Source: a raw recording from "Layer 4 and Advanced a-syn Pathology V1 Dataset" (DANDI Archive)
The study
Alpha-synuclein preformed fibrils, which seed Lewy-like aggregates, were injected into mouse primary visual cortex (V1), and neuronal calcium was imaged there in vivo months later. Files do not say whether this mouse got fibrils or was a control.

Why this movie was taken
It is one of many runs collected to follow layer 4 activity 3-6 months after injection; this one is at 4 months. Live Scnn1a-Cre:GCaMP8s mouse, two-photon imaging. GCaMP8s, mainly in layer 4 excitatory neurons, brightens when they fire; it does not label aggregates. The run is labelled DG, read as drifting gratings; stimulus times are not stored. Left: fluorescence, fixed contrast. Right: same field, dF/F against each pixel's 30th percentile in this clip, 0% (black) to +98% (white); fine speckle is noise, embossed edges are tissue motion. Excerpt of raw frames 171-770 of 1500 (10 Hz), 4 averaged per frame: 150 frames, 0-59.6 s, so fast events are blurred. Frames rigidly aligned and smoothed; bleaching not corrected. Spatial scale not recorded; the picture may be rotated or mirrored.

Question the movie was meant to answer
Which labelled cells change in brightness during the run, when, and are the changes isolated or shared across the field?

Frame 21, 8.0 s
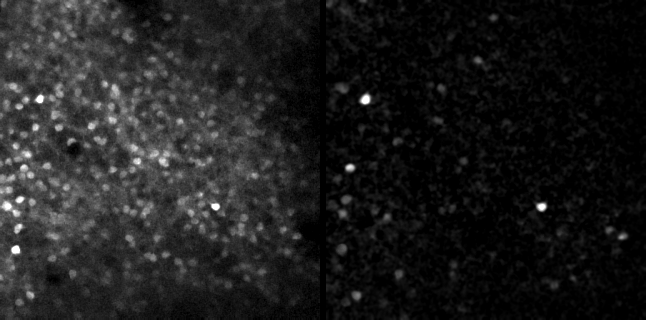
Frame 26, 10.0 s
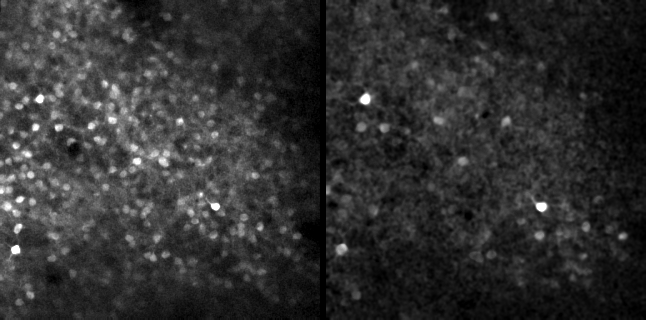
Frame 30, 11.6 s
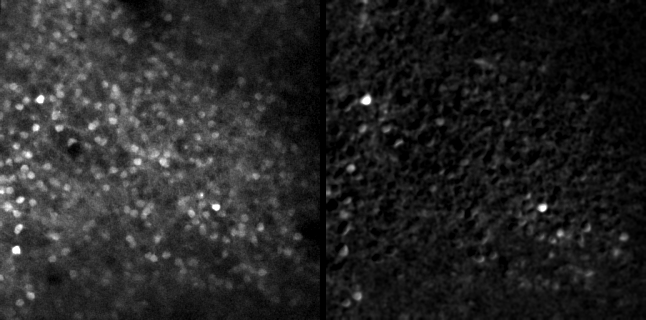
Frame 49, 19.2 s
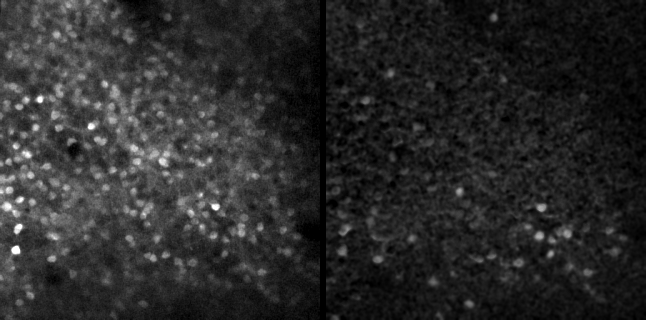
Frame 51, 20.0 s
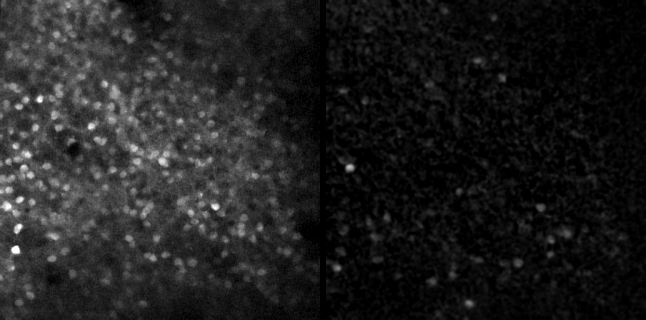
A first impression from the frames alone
An antiphase neuron skips cycles but returns on the same four-second grid. This soma brightens near 4, 8, 12, 16, 20, 24, 32, 36 and 52 s. It skips some cycles, including the stretch from 40 to 48 s, yet its return at 52 s is a whole number of four-second steps after 36 s. Uniform light or focus changes cannot brighten one cell while the field dims. Keeping phase across silence suggests an external clock, probably the grating sequence, with a second factor such as stimulus direction, adaptation or arousal deciding whether the cell responds. It could be an OFF or inter-stimulus responder, or a cell released from inhibition when the shared drive stops. The stimulus cause is inference.

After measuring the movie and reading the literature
Off-beat visual neuron weakens more than it skips
One mouse visual cortex cell brightens every four seconds just as most neighbours dim; it responds clearly in 12 of 14 cycles, including most of those it was said to skip, probably at the end of each visual stimulus.

The test that would settle the cause, alignment to grating times, cannot be run because none are stored. What follows is timing, with cause inferred.

Most cells in this layer 4 field brighten together every four seconds. One soma near the left edge (x=23, y=167) does so as the field dims, peaking 1.58 s after it. That part of the first report is right. 'Skips cycles' is largely wrong.

The soma responds clearly in 12 of 14 cycles: its rise exceeds every one of 59 off-grid rises. The stretch from 40 to 48 s, said to be silent, holds three such responses, and the motion-corrected soma there ranks first or second among 61 nearby cells. At 28 s the response is marginal. At 56 s it vanishes after motion correction, so a true failure there is possible. Among the 12 clear cycles, strength varies about four-fold. Keeping phase across a long silence was mostly an effect of the dF/F display, in which weak responses are nearly black.

Artefact does not explain the strong cycles. Timing holds for neuropil coefficients 0 to 1, and eleven of twelve neighbours follow the field. Rotating cycles never reproduces the locking (p<=5e-5). Four-frame averaging blurs onset to 0.4 s and could fold a fast rhythm to a slow one, but the same period recurs in four mice. The excerpt limits the test to 14 whole cycles.

An external clock is likely. Four seconds is the strongest field period in five of five grating recordings, and 24-83% of cells are locked to it. In the one spontaneous recording only 10 of 451 cells are locked. Against a clean absence, the spontaneous field still gives p=0.011; it was taken a month earlier in an unmatched field.

Antiphase cells are rare: two of 122 strongly locked cells here and two of 51 in another grating run of this mouse. The other three mice show none, but have only 2, 9 and 3 strongly locked cells, so this says little. The claim therefore covers four cells in one mouse.

The best reading is an OFF or inter-stimulus cell (about 70%). Rebound from inhibition and a late ON response are not excluded. Amplitude follows neither the preceding field rise nor fall, nor significantly the other antiphase cell, with only 14 cycles. No link to fibrils can be drawn, since injection status is not given.

OFF-dominated V1 cells are common (PMC9072422), and the nearest opened paper describes delayed V1 activity after gratings (PMC4537103). What remains new is this individual example.

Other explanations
1) Rebound from inhibition when shared drive stops: about 0.15 as a distinct mechanism; not separable from OFF input without stimulus times. Against: amplitude does not follow the preceding field rise (rho 0.13, p 0.67) or fall (-0.18, p 0.54), but field signal is a poor proxy for inhibition and n=14. 2) Late ON response within the grating: about 0.1; stimulus timing is unknown, so this is not excluded. 3) Neuropil over-subtraction, light, focus or motion: <0.02 for the strong cycles; present in raw soma, absent in 11 of 12 neighbours. Motion does plausibly account for the 56 s bump. 4) Intrinsic oscillator: about 0.03; 4 s dominates 5 of 5 grating runs, though the spontaneous run has a weak 4 s component (p 0.011). 5) Averaging alias: 4 raw frames averaged give 2.5 Hz, so a fast rhythm could in principle fold to 4 s; <0.02, since the same period recurs in four mice and the soma shows multi-frame rises and decays. 6) Second factor deciding whether the cell fires: needed for at most 2 of 14 cycles; a factor scaling amplitude is open. 7) Fibril pathology: cannot tell; injection status not recorded.

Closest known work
Nearest opened: PMC4537103 (passages read). Grating flashes in awake mouse V1 (mainly L2/3) evoke early spiking and a late reactivation lasting about 2 s, seen by patch clamp and calcium imaging. Same: delayed V1 activity after a grating. Differs: flashes of tens of ms, not offset-only cells, not layer 4 GCaMP8s. PMC9072422 (passages read): V1 cells classed 55% OFF, 27% ON by kernels. Same: OFF-dominated V1 cells are common. Differs: luminance receptive fields, not grating offset. PMC7092962 (passages read): about 90% of layer 4 neurons respond to drifting gratings, fitting the wide locking here; no match for offset terms. PMC6971207 (passages read): Scnn1a layer 4 imaging with gratings and grey intervals; no offset responses in the passages read. PMC5519560 (passages read): strong neuropil responses to gratings in layer 2/3; explains the field rhythm, not the antiphase cell. PMC8643497 (not opened; opening only): striatal-seeding synuclein model, different site. Left as new: only the individual example and its counts in this dataset.

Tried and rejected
Matching fields of mouse 1389 across movies: registration failed (correlation 0.09, 0.06), so same-cell replication is impossible. Recovering a direction order from population similarity: no lag stands out (largest mean correlation 0.04 at lag 8). Explaining amplitude: field rise, fall, order (rho -0.45, p 0.11) and covariation with the other antiphase cell (rho 0.45, p 0.10) are all non-significant with n=14. My first reading, a response in all 14 cycles, was narrowed to 12 after the off-grid and motion-corrected tests. Weak antiphase ROIs (fraction <0.3) not counted, as neighbouring periods reach the threshold at the 1% level. My earlier 1.2-1.6 s rise lag was replaced by the 2.0 s trough lag and 1.58 s peak lag. The full 1500-frame test could not be run; only 150 averaged frames are available.

